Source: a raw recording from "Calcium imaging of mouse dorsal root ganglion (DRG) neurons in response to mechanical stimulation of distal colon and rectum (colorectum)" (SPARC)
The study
The authors keep the colorectum, spinal nerves and DRGs connected ex vivo, stimulate the colorectum mechanically and then chemically, and image whole ganglia to find which sensory neurons respond and where they lie. This is one of many recordings across ganglia, mice and stimuli, collected to survey these neurons; nobody chose it for what it shows.

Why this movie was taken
It records the L2 DRG of mouse 20180525 (male, 20.1 weeks, saline group) during what the file name suggests is graded colorectal distension (steps from 15 to 60 mmHg); this reading is only probable, and onset times are not recorded. VGLUT2 sensory neurons express GCaMP6f (brighter when calcium rises). Only a small share of a ganglion's neurons serve the colon. Top panel: widefield fluorescence, reduced in size. Bottom panel: the same field, aligned, showing each spot's rise over its baseline relative to its surroundings (black none, white 4%), lightly smoothed in space and time. It hides changes shared by the whole field; focus shifts, movement, debris or dust can also light it up. 174 frames, 0 to 32.9 s, about 0.19 s apart; one in 19 was kept, so brief events can be missed. Scale not recorded.

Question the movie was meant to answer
Do any cells in this ganglion change calcium during the recording, and if so where, when and how often?

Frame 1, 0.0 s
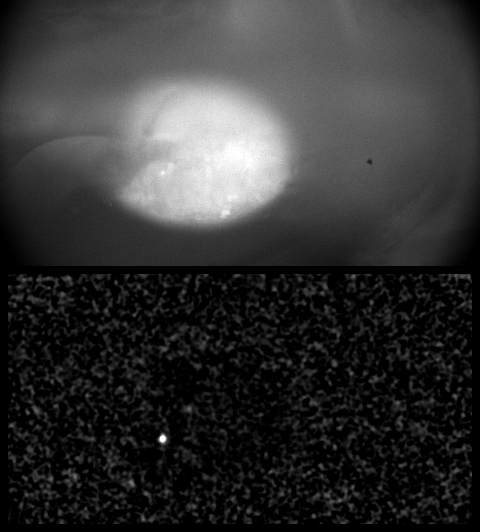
The L2 dorsal root ganglion holds the cell bodies of sensory neurons whose axons run to the periphery and to the spinal cord. A small share of them innervate the colorectum. When stretch opens mechanosensitive channels in their endings, spikes travel centrally and can also invade the soma, where voltage-gated channels admit calcium. GCaMP6f in the VGLUT2 neurons binds that calcium and brightens, then fades over hundreds of milliseconds or longer as calcium is cleared, so each soma reports recent firing. Graded distension, if that is the stimulus here, would test which neurons respond and at what pressure.

At the start the ganglion is largely quiet but not silent. Its packed somata and out-of-focus tissue glow as one bright oval with a few brighter cells, a resting signal that does not itself indicate firing. One compact, soma-sized spot near the ganglion's tapered edge is already well above its baseline, and it coincides with one of those brighter cells. That neuron probably holds raised calcium, either from firing before the recording began or from spontaneous activity. Its rise was not captured and the stimulus time is unknown, so it cannot yet be tied to the colon. The surrounding weak speckle extends beyond the ganglion, as noise would.

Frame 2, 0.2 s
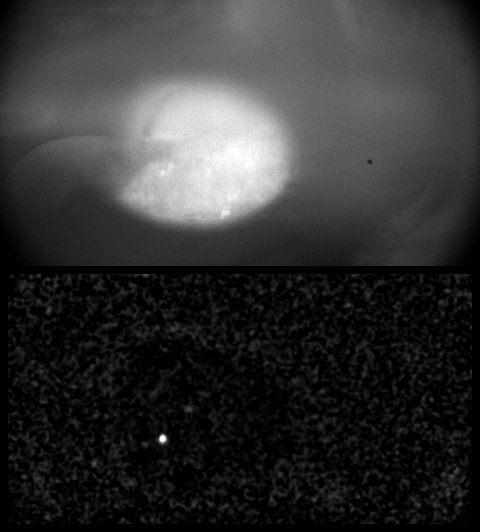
The same neuron near the tapered edge still holds raised calcium, and no other cell has clearly joined it. Its signal stays compact and fixed in place while the speckle around it reshuffles, which supports a real, soma-confined signal over noise. Little visible decay in 0.2 s is expected: somatic calcium is cleared and GCaMP6f releases it over hundreds of milliseconds or more, and the temporal smoothing and the 4% display ceiling would hide a small decline. Continued firing and slow recovery from an earlier burst therefore both remain possible.

A much weaker spot deeper in the ganglion keeps its position in both frames, unlike the speckle. It could be a second neuron with slightly raised calcium, but it is close to the noise, and two smoothed frames are not enough to call it active. The rest of the ganglion shows no local response, so there is no sign yet of a group of neurons being recruited together, as an effective distension step might do.

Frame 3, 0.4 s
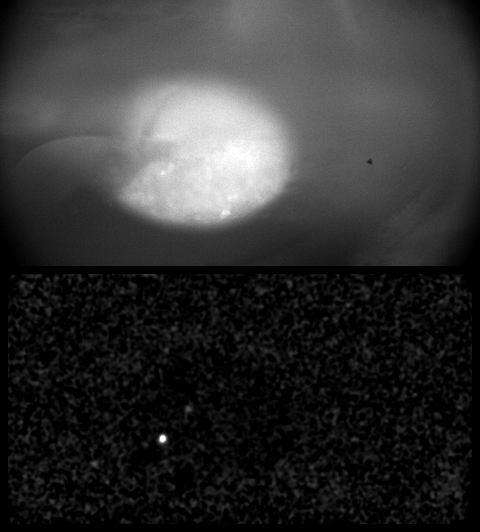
The same single neuron near the tapered edge still holds raised calcium, and no further cell has clearly been recruited. Its soma-confined GCaMP6f signal shows no visible decay across the first three frames. That fits sustained firing or slow calcium clearance, but the display ceiling and temporal smoothing still prevent a choice between them.

The weaker spot deeper in the ganglion also persists, so random speckle is now less likely. Persistence alone does not make it a neuron, though: another faint spot, just beyond the ganglion's tapered tip, also holds its place in these two frames, where a cluster of sensory somata is not expected. Both could reflect slight tissue movement or a focus difference from baseline, and the inner one lies near the border between sharp somata and blurred tissue. A rise and fall confined to the inner spot would be better evidence of a second active cell.

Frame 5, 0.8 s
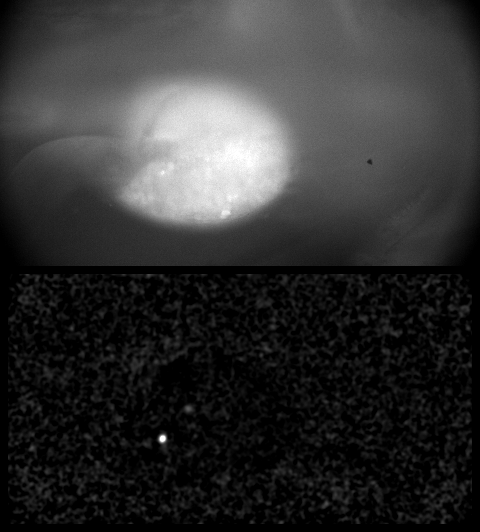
The ganglion still has one clearly active neuron, the soma near the tapered edge, which has now held raised calcium for 0.8 s. Its raw fluorescence, which the display ceiling does not limit, stays about 13% above its immediate surroundings with no clear decline. In a similar preparation, somatic GCaMP6f returns to baseline within 1-2 s of firing (PMC6513768), so a single brief burst just before the recording should by now have faded noticeably. Continued firing is therefore more likely than the tail of one burst, with unusually slow clearance the alternative.

The weak inner spot persists and looks slightly rounder, while the faint spot beyond the tapered tip has sunk into the noise. That removes one reason to dismiss the inner spot, but it has shown no clear rise or fall.

At 0.6 s a diffuse faint patch appears along the ganglion's blurred margin beside a darkened area, then weakens. This paired change, much broader than a soma, probably reflects slight tissue movement or refocusing rather than neurons firing together. Both compact spots barely change through it, so that shift alone does not explain them.

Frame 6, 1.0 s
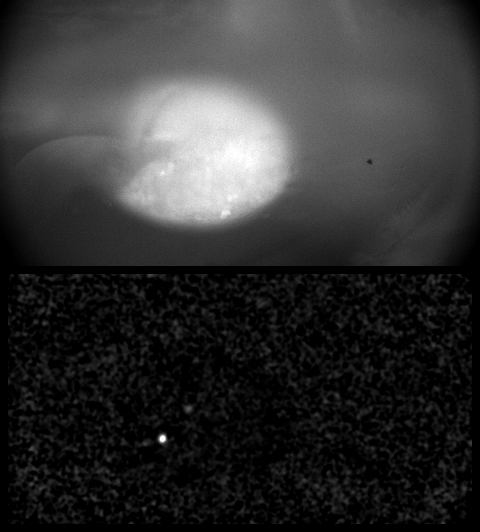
The ganglion's calcium activity has not visibly changed: the soma near the tapered edge still holds raised calcium, and no other neuron has been recruited. A full second in, its raw fluorescence is still about 13% above its surroundings, level to within about 1%, so no decline is being hidden by the display ceiling. Ongoing firing, or else very slow clearance, remains the likelier reading over the tail of one brief burst.

The darkened area along the ganglion's blurred margin has now largely filled back in. A disturbance that broad, reversing within about half a second, fits a small tissue shift or refocus that has settled, and it argues further against a population response there. The weak inner spot outlasts it at nearly the same strength, so it does not follow that movement. It could be a neuron with slightly raised calcium or a lasting small offset from baseline. Without a rise or fall of its own, it still cannot be counted as active.

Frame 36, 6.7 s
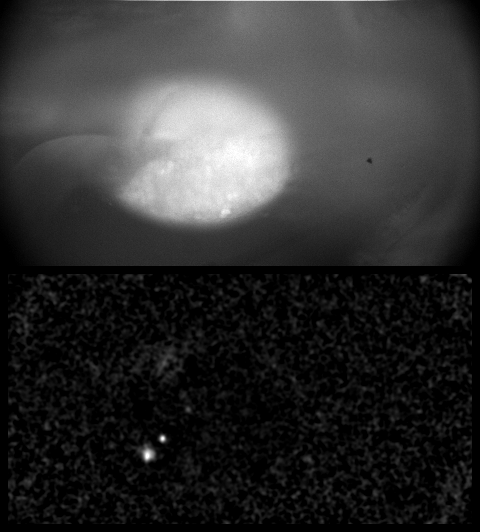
A second sensory neuron has become active: a soma between the first active cell and the ganglion's tapered tip, at baseline at 1.0 s, now carries a strong GCaMP6f signal. Its calcium starts to climb at about 2.4 s and takes some three seconds to reach a plateau, from 5.5 s onward. So gradual a build-up suggests repeated firing whose calcium sums, rather than one spike. Its broader, uneven signal, about twice as wide as the first cell's, could come from a larger soma, scattered light or an adjoining cell.

The first neuron holds its calcium level until about 2.8 s, then falls, partly recovers between about 5 and 6 s, and falls again. It is probably firing less, with another burst on the way down. The whole field first shifts slightly at 3.2 s, after the second cell has begun to rise and the first to fall, and neighbouring somata changing in opposite directions also argue against a shared shift. A distension step could have recruited the second cell, but so could spontaneous firing.

The weak inner spot has faded slightly, still near the noise. The diffuse patch on the blurred margin keeps changing shape, as tissue movement would, without resolving into cells.

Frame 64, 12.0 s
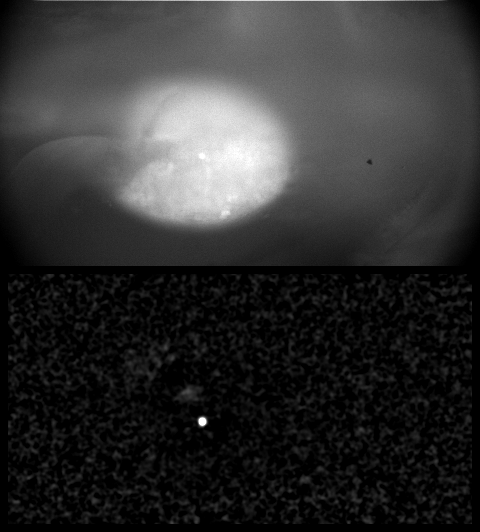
A third sensory neuron has joined the first two and outlasted them. A soma farther inside the ganglion, near the border with the blurred tissue, starts to rise at about 7.0 s, is strongly raised by 8.0 s and stands out in the raw fluorescence, where no bright cell was visible at 6.7 s. Its calcium dips at about 10.4 s and climbs again to a second maximum by 11-12 s, so it has probably fired in two long bouts.

The first two neurons fall back while the third is active. All three are raised together from about 8 to 10.5 s; the first is near baseline by about 11.4 s and the second by 12.0 s. Falls lasting several seconds are slower than the 1-2 s recovery reported for such somata (PMC6513768), so firing probably dwindled rather than stopped at once. Staggered but overlapping activity could reflect different distension thresholds and adaptation, or independent spontaneous bursts.

The weak inner spot, beside the third neuron, has declined into the noise between about 6 and 11 s. It could be a weakly raised cell recovering, although its rise was never seen. A blurred patch near the third neuron appears at about 8 s and outlasts the flickering margin. It could be a deeper, out-of-focus cell or a tissue shift.

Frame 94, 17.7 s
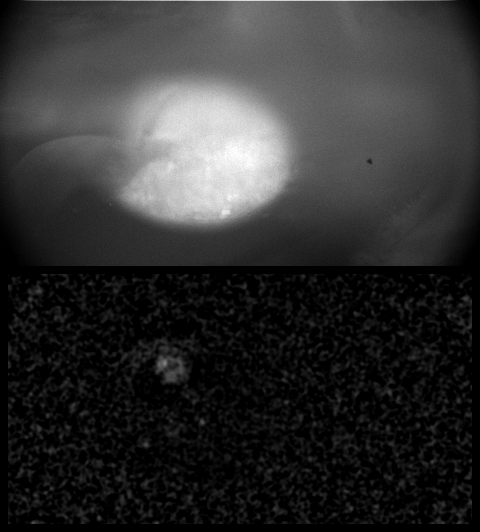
The third neuron has cleared most of its large calcium load, firing again as it did so. Its calcium falls from about 13.2 s, rises once more at 14.6 s, and is near baseline by 16.2-16.7 s, when its soma no longer stands out in the raw fluorescence. At 17.1-17.5 s a smaller GCaMP6f rise appears at the same position and is fading by 17.7 s. So small and brief a transient would fit one or a few spikes, in contrast to the earlier sustained response.

The second neuron's position lights up weakly from about 13 to 16 s, at roughly a third of its earlier rise, so it has probably fired again at a low rate. No strongly active neuron replaces the third. A fainter speck nearer the tapered edge, at about 17.6 s, lies between the first two cells and is too weak to count.

In the blurred part of the ganglion, a mottled patch much wider than a soma has persisted for over a second while its edges change. It could be an out-of-focus neuron whose light is scattered by overlying tissue, but its uneven, shifting outline beside a dark crease makes tissue movement or refocusing at least as likely. The earlier blurred patch near the third neuron faded as that cell recovered.

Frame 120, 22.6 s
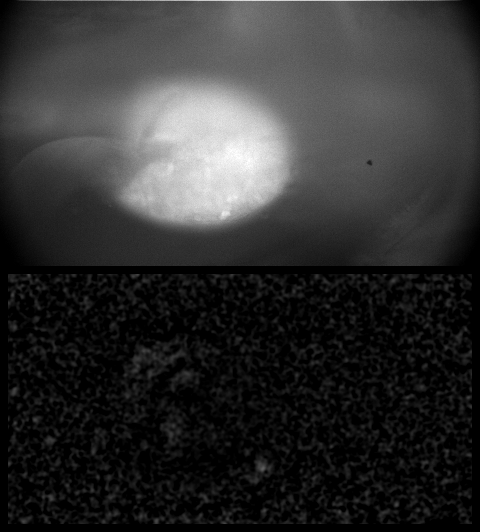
The third neuron keeps firing in small, separate bouts. The same compact soma near the blurred border rises and falls at about 19.1, 19.9 and 21.5 s and is near baseline again by 22.6 s. Each transient adds about 2-4% to its raw fluorescence, far less than the earlier sustained response. In a similar preparation a single spike gave a rise of more than 3% (PMC6513768), so these could be one or a few spikes each, though slow sampling cannot separate them. This soma has therefore moved from sustained to intermittent firing instead of falling silent.

No strong response occurs elsewhere. A patch near the rounded margin, away from the tapered tip, appears at 22.4 s and strengthens by 22.6 s, but it also flickered at about 19.4 and 20.5 s. It may be another neuron, but its soft outline, about twice the width of the first or third cell, and its position near the ganglion's edge leave movement or refocusing possible.

The mottled patch in the blurred tissue has become a crescent that vanishes and returns within half a second. Such reshaping favours movement over the out-of-focus neuron considered earlier, and the weak, diffuse patch nearer the tapered end is similarly doubtful.

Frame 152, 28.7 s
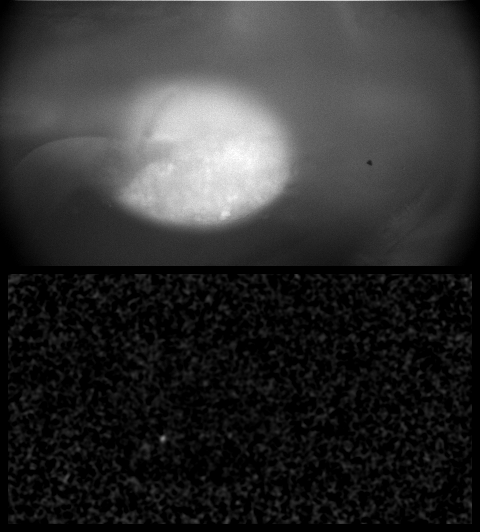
The first neuron is active again. The compact spot now standing near the tapered edge lies exactly where that soma was raised at the start, in a position at baseline since about 12 s. It rises from about 26.9 s and holds a plateau from 27.6 to 28.7 s, at roughly a third of its initial raw rise, so it is probably firing again at a lower rate. The field jumps as this begins, but the signal persists once the jump is over, and a similar displacement at 20-24 s left this soma dark, so movement alone does not explain it.

The third neuron fires weakly twice more before this, at about 25.3 and 26.5 s, and is then quiet.

Other changes are less certain. A soft spot near the ganglion's edge beyond the second neuron lasts from about 25.1 to 26.2 s, and a broad one near the rounded margin from about 25.3 s until it is lost after 28 s. Both are much wider than the active somata and appear just after a field shift at 24.8 s, so they could be out-of-focus cells responding briefly or displaced tissue. The patch seen near that margin at 22.6 s flickers again, then goes. The mottled blurred tissue settles too, while the compact soma stays. No large group of neurons is recruited together.

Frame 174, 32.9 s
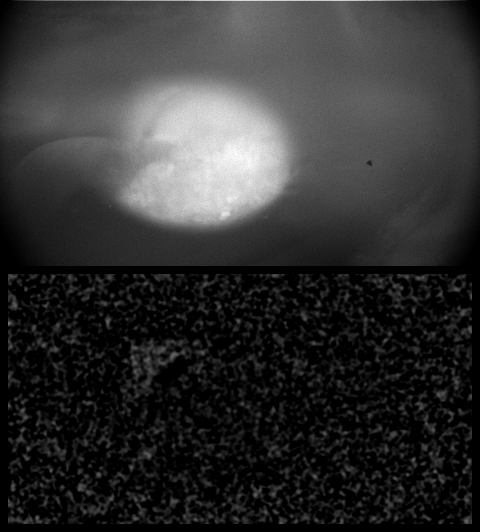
The ganglion ends with one neuron weakly active. The first neuron holds its second, smaller response until about 30 s and is back near baseline by 31.9 s, as expected of a soma whose bout of firing has ended.

Its neighbour, the second neuron, has come back too. A weak signal at that soma's position rises from 28.6 s, peaks near 30.7 s at about 40% of its first response, sinks at about 32.0 s and is climbing again at the end. The two cells are therefore raised together for about two seconds, again with the first cell leading. The third neuron stays quiet.

Near the rounded margin, a soft-edged signal appears at about 31.4 s and is lost by 32.7 s, in the same place as the broad one at 25-28 s. A brief spot beyond the second neuron at 30.4 s also repeats an earlier position. Recurrence in place makes out-of-focus neurons somewhat more plausible, but both remain faint.

The blurred tissue is dark above and bright below at 32.3 s, then the reverse by 32.9 s, as a moving fold would produce; the final frame is also noisier throughout. Overall, three neurons responded strongly at overlapping times, and each became active again more weakly. Without stimulus times, none can be assigned to the colorectum.

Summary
Sensory somata in this L2 ganglion report firing through calcium: spikes from peripheral endings can invade the soma and open calcium channels, and GCaMP6f brightens until calcium is cleared. Most of the ganglion showed no local response. Three neurons responded strongly, at staggered but overlapping times, and each later became active again more weakly. The first, near the tapered edge, was already raised at 0.0 s, level until about 2.8 s, and near baseline by about 11.4 s; it returned from 26.9 to about 31.5 s at a third of its initial rise. The second, its neighbour, rose from about 2.4 s, was highest at 5.5-7.5 s and faded by 12 s, with weak returns at 13-16 s, 28.6-32 s and in the last second. The third, farther inside, rose at 7.0-8.0 s, stayed high until about 13 s with a dip at 10.4 s, then gave smaller transients at about 14.6, 17.3, 19.1, 19.9, 21.5, 25.3 and 26.5 s.

Softer, wider spots near the margins are possible out-of-focus responses. The changing blurred patches probably reflect tissue movement.

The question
Yes: three cells clearly change calcium, and the movie shows where and when. The first lies near the tapered edge and has two episodes, the onset of the first not captured. The second lies between it and the tip, with one strong episode and two or three weak ones. The third lies near the blurred border, with one long response in two bouts and about seven small transients. Counts are of resolved transients, not spikes: frames are 0.19 s apart, and in a similar preparation spikes merge above about 4 Hz (PMC6513768). Field shifts do not explain these three, since the second began before the first shift and the late returns are absent during similar displacement. The weaker margin spots cannot be counted confidently. Without stimulus times, neither colorectal innervation nor pressure thresholds can be assigned.

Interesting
1. The third neuron moves from about six seconds of sustained calcium to small separate transients, then silence. This could be adaptation to continuing stretch, stepwise release of pressure, or spontaneous bursting that runs down. Confidence in the sequence is high, in the cause low. Logged pressure, repeated distensions and no-stimulus controls would test it.

2. The first and second neurons lie close together and are active together twice, the first leading each time. Shared input or chance could explain one pair. Coupling through satellite glia is known, but dye coupling of neurons to glia around neighbours was absent in 3-month mice and found only from 8 months (PMC9916822), and this mouse is under five months old. Confidence in the overlap is high, in coupling low. Gap-junction blockers and paired recordings would test it.

3. The first and third neurons stayed quiet in another recording of the same field during mucosal shear, in which other cells responded strongly. That would fit afferents sensitive to distension but not shear, known as muscular afferents in lumbosacral ganglia (PMC6513768), but one recording of each cannot exclude chance. Confidence in the difference is high, in the class low. Alternating the two stimuli with logged onsets would test it.

